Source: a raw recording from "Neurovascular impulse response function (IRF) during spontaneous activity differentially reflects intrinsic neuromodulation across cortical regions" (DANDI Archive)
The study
The authors image the dorsal cortex of awake, head-fixed mice through a wide-field microscope during spontaneous activity, recording neuronal calcium, a neuromodulator (norepinephrine or acetylcholine) and blood signals together, with pupil size, whisking and body movement.

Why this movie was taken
It is one of many resting-state runs, not chosen for its content, and may be uneventful. Male Thy1-jRGECO1a mouse, about 260 days old; no stimulus. One of two imaged hemispheres, front up, midline at left (picture may be rotated or mirrored). Four simultaneous panels of the same field, left to right: calcium (jRGECO1a dF/F), norepinephrine (GRAB-NE dF/F), total hemoglobin change (blood volume), deoxyhemoglobin change; brighter means more. These are processed change-from-baseline movies, lightly smoothed, masked in black, each panel with its own contrast. Single cells are not resolved; vessel outlines or dimming in panels 1-2 can be artefacts. The clip is 188 frames, 0 to 37.4 s, about 0.2 s apart (two 10 Hz frames averaged), from late in a 6000-frame run. Pupil diameter (1.5 s means) ranges 0.13-0.24 of eye diameter, highest around 12-15 s; whisking is highest in the first 3 s. Scale not recorded.

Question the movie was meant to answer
How do spontaneous neuronal calcium, norepinephrine and hemoglobin signals relate over time and across cortical regions, and does this depend on arousal?

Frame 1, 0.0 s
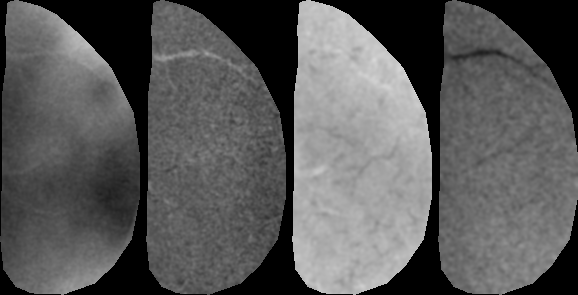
The dorsal cortex of an awake mouse is at work here without any stimulus. Thy1-driven jRGECO1a reports pooled calcium, and so spiking and synaptic drive, mainly in excitatory pyramidal neurons and their processes. GRAB-NE reports norepinephrine released by locus coeruleus axons, which branch widely across cortex and fire more with arousal. Active neurons and astrocytes normally signal arterioles to dilate about a second later, so blood volume rises and fresh inflow washes out deoxyhemoglobin; norepinephrine can also constrict vessels. The run asks how these signals track one another across regions and arousal levels.

At this moment calcium is patchy: frontal-lateral cortex is relatively active, the posterior margin moderately so, and a posterior-lateral territory is quiet. Norepinephrine is fairly even and modest within its scale, as expected of a diffuse projection. Total hemoglobin sits close to its baseline almost everywhere (about -0.2 uM), with short vessel segments near the midline higher, while deoxyhemoglobin is about 2 uM below baseline and lowest in the large frontal vessel, probably a vein. Together these suggest a cortex that is well oxygenated rather than unusually full of blood. Whisking is at its highest of the clip, though far below the run's maximum, so the animal is probably behaviourally active. The same frontal vessel stands out in GRAB-NE, more likely residual hemoglobin contamination than local release.

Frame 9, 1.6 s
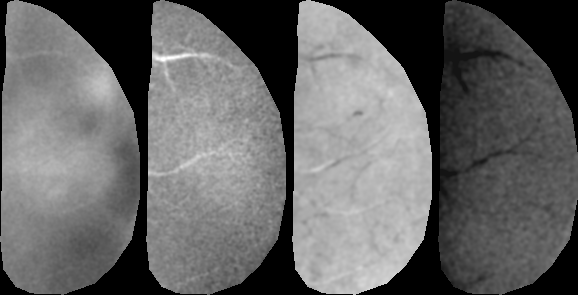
Excitatory networks are switching between regional patterns within a fraction of a second. By 0.2 s, pyramidal populations in frontal-medial and mid-lateral cortex, probably motor and whisker somatosensory areas, are active together, as expected if the mouse is whisking. The quiet lateral territory was therefore only momentarily silent. Lateral calcium then narrows to a strip and fades by about 1 s, leaving activity in a frontal-lateral focus and a broad central-medial zone, so the drive shifts between areas.

GRAB-NE signal is higher than at the start, especially in central-lateral cortex, but it fluctuates on the way. Whisking fits an arousal-linked rise in norepinephrine, but the pupil is not enlarged and hemoglobin could contribute.

Total hemoglobin dips by about 1.5 uM at 0.6 s, with central arteries darkening, and is back at baseline by 1.0 s. Deoxyhemoglobin then falls by about 2 uM, most strongly in veins and frontally near the midline, without any gain in volume, so oxygenation rises. Faster inflow could do this, and so could better-oxygenated arterial blood: in moving awake mice, faster breathing raises cortical oxygenation even when dilation is blocked (PMC6893036). The same veins brighten in GRAB-NE, strengthening the case for contamination there.

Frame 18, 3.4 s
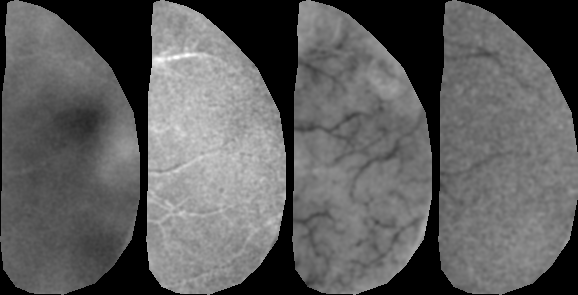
The cortical vasculature is ending its phase of high perfusion. Total hemoglobin falls slowly until about 2.4 s, then steeply, most strongly along branching vessels with no matching deoxyhemoglobin pattern. These are therefore probably pial arteries constricting or relaxing from dilation. Deoxyhemoglobin climbs back and the dark veins fade by 3.2 s, as expected if inflow slows and washout weakens.

Pyramidal populations in the frontal-lateral focus are most active near 2.2 s, dip, and recover at 2.8 s. By 3.4 s calcium is low over most of the cortex, especially just behind and medial to that focus, while a lateral strip becomes active. The frontal-lateral tissue keeps more blood volume than its surroundings, consistent with local neurovascular coupling delayed by about a second.

GRAB-NE dips, then rises broadly from 2.8 s. Norepinephrine may be reinforcing constriction, but arterial darkening begins before this rise, and falling hemoglobin absorption could itself brighten the sensor.

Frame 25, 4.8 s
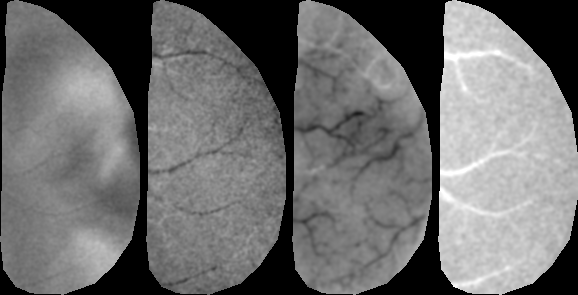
The cortex is now in the low-flow, deoxygenating phase that follows arterial narrowing. Deoxyhemoglobin climbs across the whole hemisphere from 3.6 s, and from 4.0 s the draining veins stand out strongly. Total hemoglobin stays low, so oxyhemoglobin falls by nearly 4 uM between 3.4 and 4.8 s: slower inflow probably leaves neurons extracting more oxygen from each volume of blood. Pial arteries remain dark, especially centrally, although blood volume eases up slightly in posterior tissue after 4.0 s.

Pyramidal networks keep switching on a much faster timescale. Central-posterior cortex activates at 3.6 s, frontal-lateral cortex joins by 3.8 s, and both quieten by 4.2-4.4 s. A lateral focus fires at 4.6 s, followed by frontal-lateral and posterior-lateral activity at 4.8 s. These patches do not match the near-uniform deoxygenation, which points to reduced flow rather than local consumption.

GRAB-NE holds its plateau until 4.4 s, then declines. Norepinephrine may be being cleared, but the veins turn dark as deoxyhemoglobin rises there, so hemoglobin absorption probably contributes.

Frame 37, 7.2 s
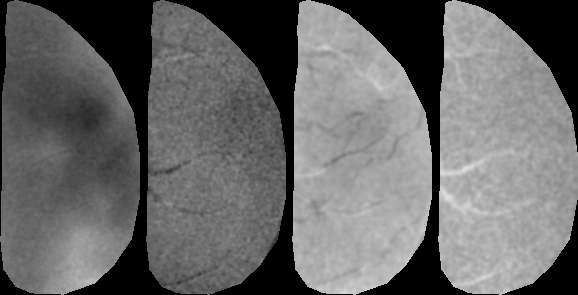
The cortex is reperfusing, with one setback, and one region shows neurovascular coupling clearly. Pyramidal neurons in the frontal-lateral focus stay active from 4.8 to 5.8 s while most other areas quieten. Blood volume then swells over that focus, peaking at 6.2-6.4 s, so local arterioles probably dilated with a lag of about a second. Deoxyhemoglobin falls across the hemisphere from 6.0 s, and by 6.8 s the frontal vein has turned dark while the others have nearly vanished: fresh inflow is washing it out. The recovery then falters: total hemoglobin drops by about 1 uM and the pial arteries darken again at 6.8 s, before both recover by 7.2 s, when the more posterior veins partly reappear.

Central-lateral cortex falls silent at 6.0 s, then far-lateral neurons fire a strong burst at 6.4 s that is over by 6.8 s, leaving posterior activity. No matching blood-volume patch has appeared there yet.

GRAB-NE falls after about 5.6 s, unevenly. Norepinephrine may be declining, relieving constriction, but rising blood absorption could also dim the sensor.

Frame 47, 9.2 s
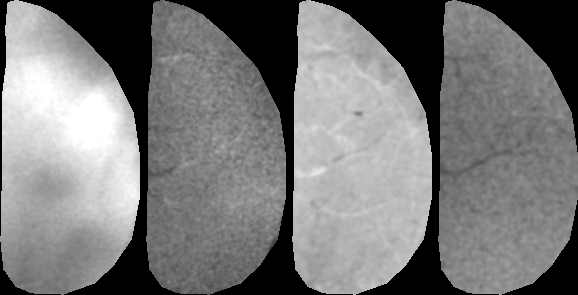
Pyramidal networks swing twice between near-hemispheric bursts and regional silence. Far-lateral neurons fire at 7.4-7.6 s, and by 8.0 s frontal-medial, frontal-lateral, central and far-lateral populations burst together. Frontal-lateral cortex falls quiet at 8.6-8.8 s while posterior-lateral cortex fades more slowly, and at 9.2 s frontal and central cortex burst again, slightly more strongly, with posterior cortex spared. Whisking stays at its median throughout, so these swings fit synchronised quiet-wake activity better than movement.

The vasculature has refilled to its baseline volume (about +0.3 uM) rather than far above it. The central dark arteries fade and several branches turn bright by 9.0-9.2 s, suggesting dilation, though one short segment stays dark. Deoxyhemoglobin keeps falling, and the central vein passes from bright to dark as fresh inflow washes it out. This began before the bursts, so it probably answers earlier activity. Lateral vessels and posterior tissue brighten at 7.6-7.8 s, perhaps the delayed response to activity at 6.4-6.8 s.

GRAB-NE shows no clear sustained rise; its dark veins fade as their deoxyhemoglobin falls, again suggesting contamination.

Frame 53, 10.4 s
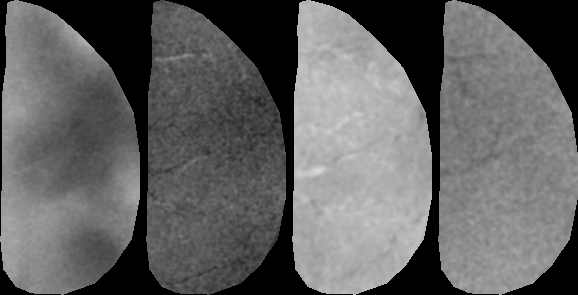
The pyramidal burst sweeps from front to back and then collapses into silence. Activity leaves the frontal-lateral focus for a central band at 9.4 s and reaches posterior cortex by 9.6 s, as far-lateral neurons fall quiet. The burst has faded by 9.8 s, and at 10.2 s a large central-medial territory is nearly silent. By 10.4 s it is partly active again and a far-lateral strip has switched on. This order suggests a travelling wave of excitation followed by a shared lull, probably synchronised network withdrawal, though sequential regional drive could look similar.

Perfusion stays high: the last dark segment fades from 10.0 s and that branch turns bright, so dilation has probably reached it. Total hemoglobin rises slightly by 10.4 s, perhaps the burst's delayed response. Deoxyhemoglobin nevertheless edges up and the dark veins fade, so washout is easing or extraction has risen.

GRAB-NE flickers, then ends lower, especially laterally; the burst brought no sustained norepinephrine rise, though high blood volume may dim the sensor.

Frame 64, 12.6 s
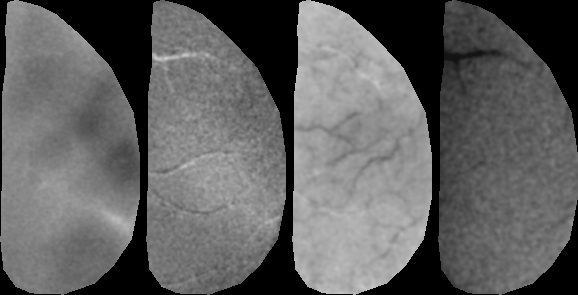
The cortex appears to pass from synchronised bursting into a more aroused, desynchronised state. Frontal-lateral pyramidal neurons burst at 10.8 s, then frontal-medial and far-lateral populations fire at 11.2 s with posterior cortex. Frontal and lateral areas fall silent by 11.6-11.8 s. Calcium then evens out at an intermediate level, with a thin posterior-lateral strip still active, as expected when large shared swings give way to local firing.

GRAB-NE rises broadly by 12.2 s, most clearly in central cortex, as pupil diameter nears its maximum and whisking rises modestly, so locus coeruleus release is likely. Falling hemoglobin absorption and movement could contribute, especially along the bright veins.

Central pial arteries begin darkening by 11.0-11.2 s, before the clear norepinephrine rise, and lose much more blood by 12.6 s; norepinephrine may reinforce constriction rather than start it. A frontal-lateral branch stays bright, perhaps dilated by local activity. Deoxyhemoglobin drops sharply after 11.8 s, blackening the frontal vein, while blood volume is falling. Delayed washout is possible, but volume had been steady near baseline for seconds. Richer arterial oxygen is another explanation: in moving awake mice, frontal cortex gains oxygen as its blood volume falls, in step with breathing (PMC6893036).

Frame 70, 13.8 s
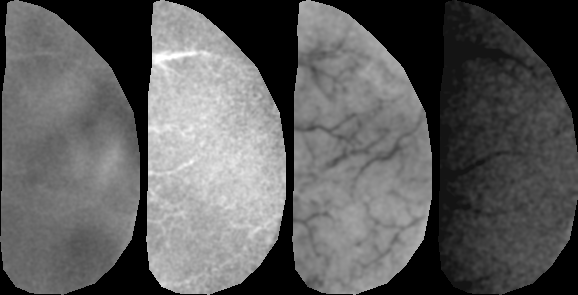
The cortex is now in the most aroused stretch of the clip, though only modestly so: norepinephrine rises across the hemisphere while its arteries constrict more widely. GRAB-NE climbs by 13.2 s, dips slightly, then jumps at 13.8 s to its highest level yet, with the pupil at its widest (0.24 against a run median of 0.20) and whisking only slightly raised, consistent with locus coeruleus release. Falling blood absorption and movement may exaggerate it, since vessels brighten too.

Total hemoglobin falls steadily. Dark arteries, first mainly central, spread to frontal and posterior branches by 13.4-13.8 s, and the dilated frontal-lateral branch loses its brightness. Such broad narrowing fits norepinephrine acting on arterial smooth muscle, although it began before the clear rise.

Deoxyhemoglobin drops further by 13.0 s and then stays low, with dark veins, unlike after the earlier constriction. Venous blood may still reflect earlier inflow, or arousal may be improving oxygenation.

Pyramidal activity stays locally variable: the posterior-lateral strip fades, the frontal-lateral margin is active intermittently, and a far-lateral patch activates at 13.8 s, without a hemisphere-wide burst. This supports desynchronisation.

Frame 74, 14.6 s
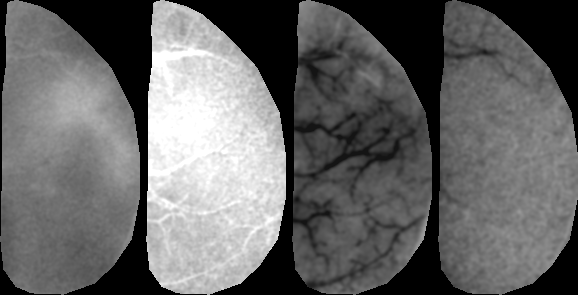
The arteries are now constricting hard, and the cortex is losing blood volume quickly. Total hemoglobin falls at every step, steepest after 14.2 s, and the pial arterial tree darkens from the central branches to the posterior ones, while a short frontal-lateral segment stays relatively bright. Veins begin to lose volume as well. Deoxyhemoglobin climbs from 14.0 s and the central dark vein vanishes by 14.6 s, so reduced inflow is now outweighing whatever had improved oxygenation. This timing does not separate delayed venous washout from an arousal-linked rise in arterial oxygen, since either would be overtaken once inflow dropped.

GRAB-NE eases slightly, then surges at 14.6 s, strongest in central-medial cortex. Constriction accelerates before this surge, so it more likely follows the rise begun around 12-13 s, plus other drives. The abrupt surge suggests a new locus coeruleus burst, though lost blood absorption or movement could inflate it.

Far-lateral pyramidal neurons stay active through 14.4 s, then activity extends forward into frontal-lateral cortex, silent until 14.2 s; blood volume has not yet answered.

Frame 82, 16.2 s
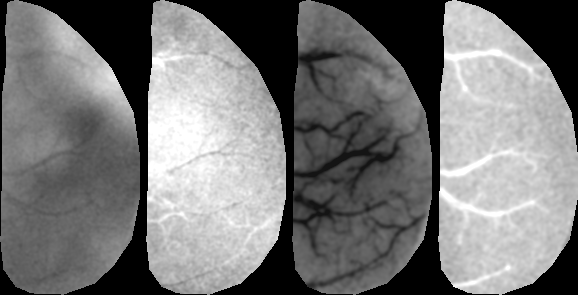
Deoxygenation now follows the constriction. Deoxyhemoglobin rises across the hemisphere after 14.8 s, and the draining veins fill with it: the central vein stands out by 15.2 s, the frontal vein has reversed from dark to bright by 15.4 s, and both keep strengthening. Total hemoglobin bottoms out around 15.4-15.6 s, then eases upward. Pial arteries remain dark, but so now do the large draining veins, which hold less blood in all while carrying more deoxyhemoglobin. Oxygen extraction from slowed blood therefore probably still exceeds resupply, and emptier arteries now feed emptier veins.

Far-lateral tissue regains blood volume first, from 15.0 s, within a second of its activity at 14.2-14.8 s; frontal-lateral tissue follows by 16.0-16.2 s, plausibly the delayed dilation to its activity at 14.6-15.4 s.

Pyramidal neurons fire a far-lateral burst at 14.8 s, then frontal-medial and frontal-lateral populations activate before a lull at 15.6 s. The frontal-lateral margin bursts strongly at 16.0 s, with a quiet zone behind it, so large regional swings are returning and desynchronisation is weakening.

GRAB-NE declines until 15.6 s and partly recovers centrally, suggesting norepinephrine is past its peak but still elevated. The central vein reverses to dark there, marking hemoglobin absorption.

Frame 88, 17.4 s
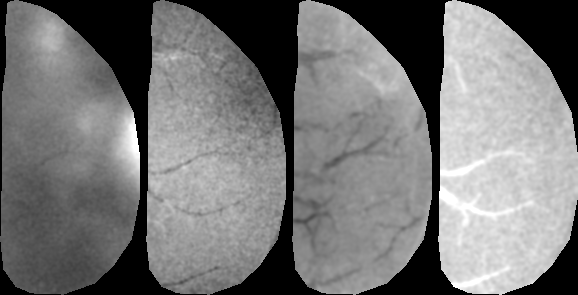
The constriction is releasing, and blood is refilling the cortex from front to back. Total hemoglobin climbs steeply after 16.6 s and the dark pial arteries fade almost everywhere by 17.4 s. Frontal-lateral cortex leads: a branch there turns bright by 16.8-17.4 s, about a second after the 16.0-16.2 s pyramidal burst, so local neurovascular dilation probably adds to a general relaxation. The frontal vein fades from 16.8 s and its main trunk is nearly gone by 17.4 s, whereas the central veins stay rich in deoxyhemoglobin, so washout has reached the frontal drainage first.

GRAB-NE falls across the hemisphere, consistent with norepinephrine being cleared and its constrictor drive easing. It dims earliest frontal-laterally, where blood returns first, so absorption probably exaggerates the fall.

The frontal-lateral burst ends by 16.4 s. Modest central-lateral activity follows beside a persistent quiet zone; at 17.4 s far-lateral neurons burst abruptly with a weaker frontal-medial patch, too recently for a vascular answer.

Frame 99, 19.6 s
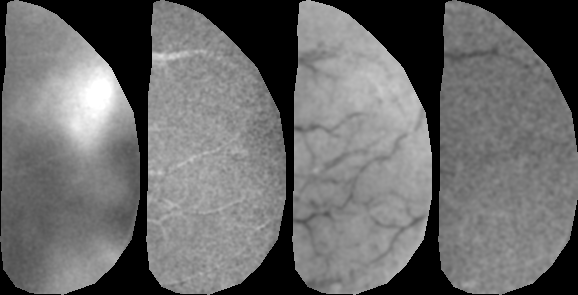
Fresh oxygenated blood now flushes the cortex. Deoxyhemoglobin falls steeply across the hemisphere from 17.4 to 18.2 s, erasing the bright central and posterior veins, then more slowly until the frontal and central veins run dark at 18.8 s. Recovered inflow is probably outpacing oxygen extraction, with venous drainage clearing front before back.

Refilling is uneven. Total hemoglobin rises to about 18.6 s, while the pial arteries, which had largely lost their darkness, darken again from 17.8 s and clearly by 18.8-19.2 s as volume dips. Tissue volume recovers by 19.6 s while those arteries stay dark, so arterial tone is rising again before the cortex has fully refilled. The frontal-lateral branch loses its dilation after 18.4 s, as its earlier drive has ended.

Pyramidal activity drops by 17.8 s, forms a frontal-lateral to central-medial band at 18.4 s, shifts to far-lateral and frontal-medial cortex at 18.8 s and a frontal-lateral patch at 19.0 s, then quietens except posteriorly. Frontal-lateral neurons burst strongly by 19.6 s, too recently for a vascular answer.

GRAB-NE drifts up by under 1% from 17.8 s and becomes more even as its frontal-lateral dimness fades alongside the local hyperemia. Its central veins flip from dark to bright as deoxyhemoglobin clears, so absorption explains much of this; no norepinephrine surge is evident.

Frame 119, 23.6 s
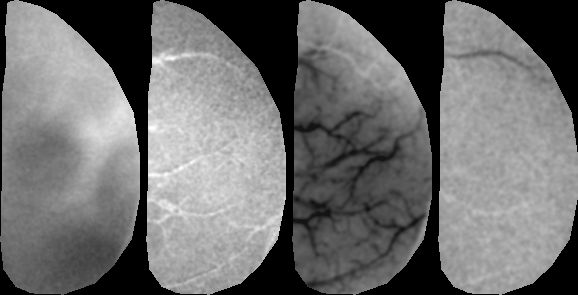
The arteries are constricting hard again, as norepinephrine apparently rises, but frontal-lateral cortex resists. Blood volume dips briefly at 20.4 s, most posteriorly, and recovers by 21 s; central and posterior pial arteries then darken from 22.2 s and steeply by 23.6 s as tissue volume falls. The central vein darkens with them, so it too is emptying. GRAB-NE climbs over the same period, strongest centrally, consistent with locus coeruleus release driving constriction. Whisking rises slightly at 21-22.5 s, but the pupil is below its median, so arousal is not clearly high. Near-simultaneity and mirrored maps (dimmer sensor where blood remains) also fit reduced hemoglobin absorption.

The 19.6 s frontal-lateral burst is followed by local hyperemia at 20.2 s, and this region keeps a bright branch through 23.6 s. Its neurons burst again, strongly along the frontal-lateral margin, at 22.4-22.6 and 23.2-23.4 s while central cortex is silent, so neurovascular dilation probably opposes the general narrowing.

Deoxyhemoglobin rises briefly at 21.0 s, reaches a low at 22.2 s with dark frontal and central veins, then climbs as inflow weakens. The frontal vein stays dark, so its drainage remains better oxygenated.

Pyramidal activity otherwise splits into frontal-lateral, central-medial and posterior patches at 20.2 s, evens out by 21.0 s, fires far-laterally at 21.8 s, and spreads across frontal cortex at 23.6 s.

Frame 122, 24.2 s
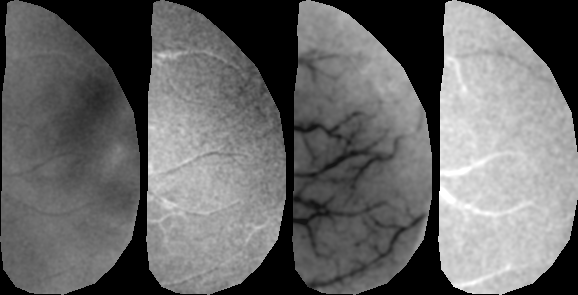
The cortex enters another deoxygenating phase, as it did after the earlier constrictions. Deoxyhemoglobin rises at every step across the hemisphere, and the central and posterior draining veins fill with it, along with a medial frontal tributary. The large frontal vein stays slightly dark, so its blood remains relatively oxygenated after the frontal-lateral hyperemia. Oxygen extraction from slowed blood probably exceeds resupply.

Total hemoglobin in the tissue has already turned upward, most steeply far-laterally and next frontal-laterally, where it had fallen least, though it slips a little at 24.2 s. The main pial arteries and the central vein stay dark and only lateral branches soften. The bright frontal-lateral branch fades into diffuse tissue filling, perhaps as blood volume moves into downstream vessels.

Broad frontal pyramidal activity contracts to a frontal-lateral focus at 23.8 s, then to the lateral margin at 24.0 s. By 24.2 s that focus is silent and only a weak lateral patch remains: another rapid burst-to-lull swing.

GRAB-NE declines, most where blood returns, so norepinephrine may be easing, but hemoglobin absorption probably contributes.

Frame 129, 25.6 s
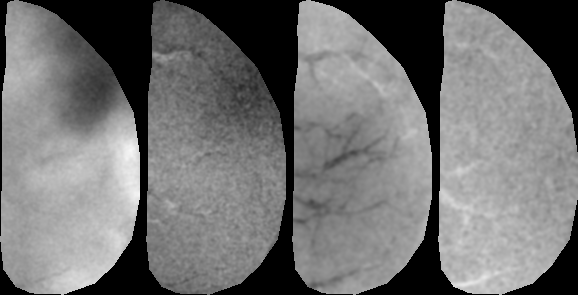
The cortex is reperfusing as its arteries relax. Total hemoglobin climbs to 25.2 s, then slips slightly by 25.6 s. Posterior and central pial arteries lose most of their darkness by 25.2 s; the branch that stays dark centrally follows the draining vein, which is still underfilled. Lateral cortex leads: far-lateral and frontal-lateral tissue reach baseline volume first, and a frontal-lateral branch brightens from 24.6 s although local neurons are silent, so this dilation probably answers their 23.6-23.8 s activity. Deoxyhemoglobin falls from 24.8 s, and the frontal tributary and most of the central vein fade as fresh inflow washes them out; posterior drainage clears last.

Pyramidal neurons burst far-laterally at 24.4 s together with frontal-medial cortex, then nearly the whole hemisphere falls quiet at 24.8 s. By 25.2 s posterior-lateral and central-lateral populations are strongly active, and by 25.6 s activity is broad with a far-lateral strip, while the frontal-lateral focus stays silent. Reperfusion precedes this burst, so the burst cannot have started it.

GRAB-NE falls broadly, so norepinephrine is probably clearing and easing constriction. Its frontal-lateral low overlaps both the highest blood volume and the silent calcium patch, so absorption, or jRGECO1a light leaking into the sensor channel (3-9% in a similar microscope, PMC11177117), may exaggerate that part.

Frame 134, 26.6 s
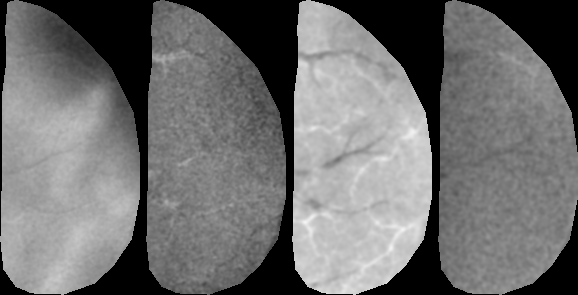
The cortex moves from recovering perfusion into hyperemia, with blood volume above baseline rather than merely regaining it. Total hemoglobin dips slightly at 25.8 s, climbs, and jumps across the hemisphere at 26.6 s to about +0.6 uM, when lateral and posterior branches, faint at 26.4 s, turn bright. These are probably dilating arteries, answering the posterior-lateral and central-lateral burst of 25.2-25.6 s about a second later, on top of general relaxation. Deoxyhemoglobin falls steeply by 26.6 s as inflow washes it out; the central vein flips from bright to slightly dark.

The frontal and central branches that stay dark in blood volume while other vessels fill overlie the draining veins. They are probably veins still underfilled as the arteries expand upstream of them, not constricted arteries.

Pyramidal activity shifts from central-lateral cortex at 25.8 s to posterior-lateral cortex by 26.4 s, then weakens and spreads. Frontal-lateral silence retreats toward the frontal margin.

GRAB-NE falls until 26.4 s and evens out, so norepinephrine may still be clearing, though rising blood absorption also dims the sensor.

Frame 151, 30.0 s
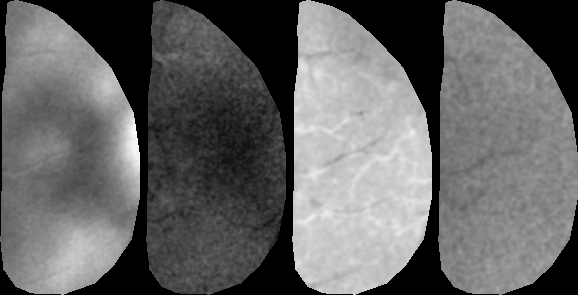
The cortex holds its hyperemia in two phases. Arterial branches stay bright to 28.4 s, and dark central and posterior veins show oxygenated blood washing through. The posterior branches then fade from 28.6 s and nearly all by 29.2 s, though tissue blood volume stays above baseline. Brightness returns from 29.8 s, about 1.2 s after the 28.6 s burst. Deoxyhemoglobin edges up as the dark veins fade, so washout is easing.

Frontal-lateral pyramidal neurons are quiet for much of this time, and the lateral part of the frontal vein carries more deoxyhemoglobin at 27.8-28.8 s. Less local dilation probably leaves its drainage poorly oxygenated.

Pyramidal activity moves from a lateral band at 27.2 s to a central focus at 27.4-27.6 s, drops at 28.4 s, then at 28.6 s erupts across the hemisphere in the strongest shared burst so far. A separate posterior burst follows at 29.8 s, just as intense locally, and by 30.0 s far-lateral neurons fire intensely around a quiet central-lateral zone.

GRAB-NE drifts down toward its baseline with frame-to-frame flicker, lowest central-laterally at 30.0 s. Norepinephrine is probably low, but the local dimming matches the calcium-quiet zone and dilated posterior vessels appear dark, so calcium-channel light and blood absorption both probably shape this map.

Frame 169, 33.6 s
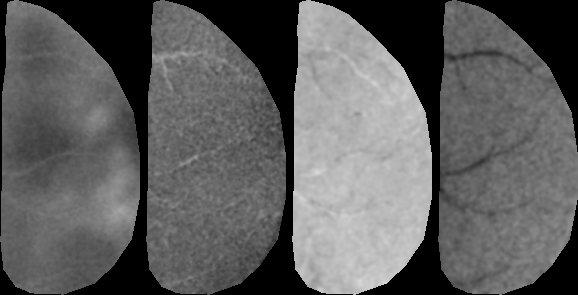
The cortex runs the clearest neurovascular sequence so far. Pyramidal activity fills central-medial and posterior-lateral cortex at 30.6 s, becomes a hemisphere-wide burst at 31.2 s, then collapses by 31.8 s, most deeply far-laterally. Blood volume dips during the burst, but central arteries brighten by 31.8 s and nearly the whole arterial tree, except frontally, is bright at 32.4 s, when volume peaks about 2 uM above baseline, so dilation probably follows the burst by about a second. Before that, posterior-lateral arteries fill at 30.2-30.6 s, plausibly answering the 29.8 s posterior burst.

Deoxyhemoglobin then drops sharply by 33.0 s and the veins run dark, as fresh blood reaches venous drainage after the arteries. Most arteries have already relaxed; a frontal-lateral branch is bright at 33.6 s.

Neurons fall silent frontal-laterally at 33.0 s, with lateral patches returning by 33.6 s.

GRAB-NE dims laterally at 31.8 s in the same frame and place as the calcium silence rather than over the bright arteries. An instantaneous match like this suggests jRGECO1a light in the sensor channel (PMC11177117) as readily as local norepinephrine. Its broad rise by 33.6 s, while calcium stays low, suggests returning norepinephrine, though falling blood volume could contribute.

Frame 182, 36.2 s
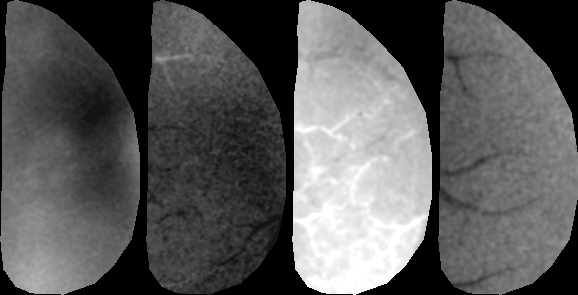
Posterior cortex now gives the most spatially specific neurovascular response of the clip. A brief hemisphere-wide activation at 33.8 s is strongest posteriorly, and posterior populations burst alone by 34.4 s, while total hemoglobin is still dipping and posterior arteries are dark. The activity spreads into central cortex by 34.8 s and peaks there at 35.2-35.4 s. Posterior tissue begins to fill at 34.8 s and its arteries are bright by 35.4 s, about a second behind these activations, and volume keeps swelling to about 3 uM above baseline at 36.0-36.2 s. Frontal cortex fills hardly at all. Central arteries brighten by 35.8 s, only about 0.5 s after the central-medial calcium peak, so earlier activity or dilation conducted along vessel walls probably contributes.

The dark veins fade by 34.8 s, then darken again by 36.2 s as fresh blood washes through. Central and frontal-lateral neurons fall silent abruptly at 35.8 s; posterior neurons burst again at 36.0 s, which may help sustain the filling, and medial activity partly returns.

The GRAB-NE rise at 33.6 s was not sustained. Dilated posterior arteries appear dark in it, marking absorption. Its central-lateral low lies outside the greatest hyperemia but over calcium-silent cortex, so a true fall in norepinephrine is possible but not secure.

